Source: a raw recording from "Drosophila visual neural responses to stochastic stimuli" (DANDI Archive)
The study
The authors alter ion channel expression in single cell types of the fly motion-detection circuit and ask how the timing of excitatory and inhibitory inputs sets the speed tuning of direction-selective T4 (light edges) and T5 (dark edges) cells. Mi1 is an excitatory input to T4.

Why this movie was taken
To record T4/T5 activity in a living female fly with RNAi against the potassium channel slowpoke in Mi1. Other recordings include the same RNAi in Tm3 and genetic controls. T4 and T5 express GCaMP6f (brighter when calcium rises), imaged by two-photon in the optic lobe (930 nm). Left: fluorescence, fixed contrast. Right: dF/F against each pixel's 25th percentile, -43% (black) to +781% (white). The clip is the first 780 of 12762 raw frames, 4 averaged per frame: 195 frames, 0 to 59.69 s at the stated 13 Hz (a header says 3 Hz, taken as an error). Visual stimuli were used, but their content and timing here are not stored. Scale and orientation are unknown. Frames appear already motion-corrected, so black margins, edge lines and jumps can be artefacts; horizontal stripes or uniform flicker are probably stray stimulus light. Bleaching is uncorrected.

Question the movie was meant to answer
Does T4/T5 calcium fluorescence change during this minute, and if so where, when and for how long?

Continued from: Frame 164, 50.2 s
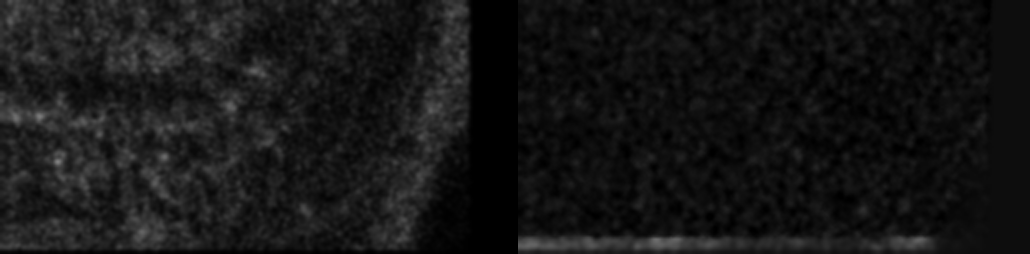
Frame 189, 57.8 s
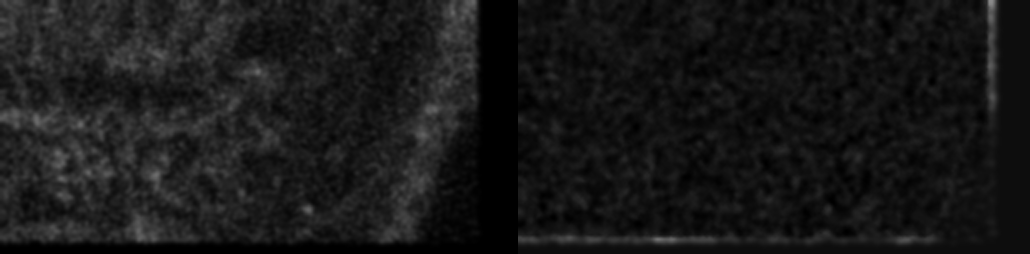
T4 and T5 cells stay near resting calcium for these 7.7 s. The terminals that carried the waves and the layered bands remain close to baseline in dF/F, with no sustained or ordered rise. The small punctum near the field edge sharpens at times, with at most a faint dF/F match at 52.6 s amid movement texture, so it is probably resting GCaMP6f coming into focus. The bright margin near 54.2 s is a registration edge.

The background is low and flat until about 56 s, so the screen was probably evenly dark with no moving edge, which explains the quiet. It then starts to climb, and the far strip rises slightly at 56.6–57.2 s and settles again, as it did when the screen began to brighten near 8 s. A light edge may therefore be entering a part of the view that the imaged terminals do not yet cover.

The pauses between waves thus follow the screen, not an internal clock. The responses so far are two strong waves during brightening and two weak ones during darkening, too few to judge the effect of slowpoke knockdown without controls.

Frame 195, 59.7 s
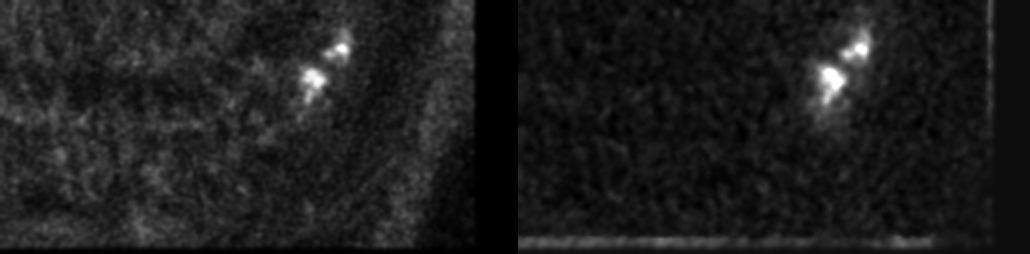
T4 and/or T5 cells begin another strong wave of calcium along the same neuropil, between the layered bands and far strip, that carried the first. After near-rest calcium through 58.8 s, a faint rise appears at the field edge by 59.1 s and two puncta just inside it brighten by 59.4 s. By 59.7 s those puncta saturate dF/F in place, and a larger cluster deeper along the line has gone from near baseline to saturation within 0.3 s, with a weak halo beyond it that may be the next terminals rising. The bands and far strip stay quiet, so movement cannot explain this.

The front follows the first wave's path at nearly the same pace, and its start comes about 3 s after the background began to climb, as it did then. This is probably the same light edge shown again, 48 s later, exciting cells with the same preference, most likely T4. The match argues that these terminals follow the stimulus reliably rather than firing on a rhythm of their own. The clip ends mid-response, so its duration is unknown.

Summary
T4 and T5 cells compare excitatory and inhibitory inputs with different timing, so each responds best to an edge moving one way. GCaMP6f reports the resulting calcium with some delay. The labelled arbors here were quiet for most of the minute, with three strong travelling responses and two weak ones.

The first wave (11.1 to about 14.5 s) passed from one cluster of terminals to the next, between the layered bands and the far strip and then below the bands, and left the field. The second (32.9 s, gone by 36.0 s) followed a band, curved and apparently left the field. Weak waves retraced the first path at about 23.4–25.2 s and the second path at 44.9–46.8 s. Another strong one began at 59.1 s along the first path and was still rising when the clip ended.

The far strip responded too, at 12.0–12.9 s and 32.0–34.8 s, in an order that followed each strong wave's direction as the wave passed. It did not respond during the weak waves.

A uniform background rose at about 7.5–14, 31–37.5 and from 56 s and fell at 20–26 and 44–50 s. It is probably stray light from a screen crossed by light and dark edges in turn. Five other flies, controls included, show the same cycle, so the waves are probably driven by the stimulus.

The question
Clearly for whether, where and when fluorescence changed; only partly for cause. Calcium rose several-fold in compact terminal groups, each for about 0.6 s at half height. The frames at 11.1–13.8 s show the first wave, those at 32.9–35.1 s the second, those at 24.0–24.3 and 45.2–46.5 s the weak ones and those at 59.1–59.7 s the last, whose end is missing. Tissue-wide streaks were movement, but the strip's brightening was not.

The movie cannot directly separate T4 from T5 or identify the layers. It cannot show what slowpoke knockdown in Mi1 does; that needs controls and the stimulus record.

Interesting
1. The first and second waves ran in opposite directions along neighbouring paths, and each path answered the other's direction at only about a quarter strength or less. These are probably adjacent lobula plate layers with opposite preferences, as known from other work [PMC5582866]. Fairly sure of the opposition, less of the layers. Test: show edges in opposite directions while imaging with a layer marker.

2. Strong waves came while the background brightened, weak ones while it darkened, and the strip responded only to brightening. The strip may be T4 dendrites in medulla layer 10, and the weak waves T5 axons in the same lobula plate layers as T4. Moderate confidence; the stimulus is inferred. Test: label T4 and T5 separately and use the stimulus record.

3. An upper band carried a weaker wave in step with the first (12.3–13.8 s), and patches rose in two bands at 24.0 s. Arbors in different layers probably share a visual location while preferring different directions. Moderate confidence. Test: repeat identical edges in several directions and average trials.

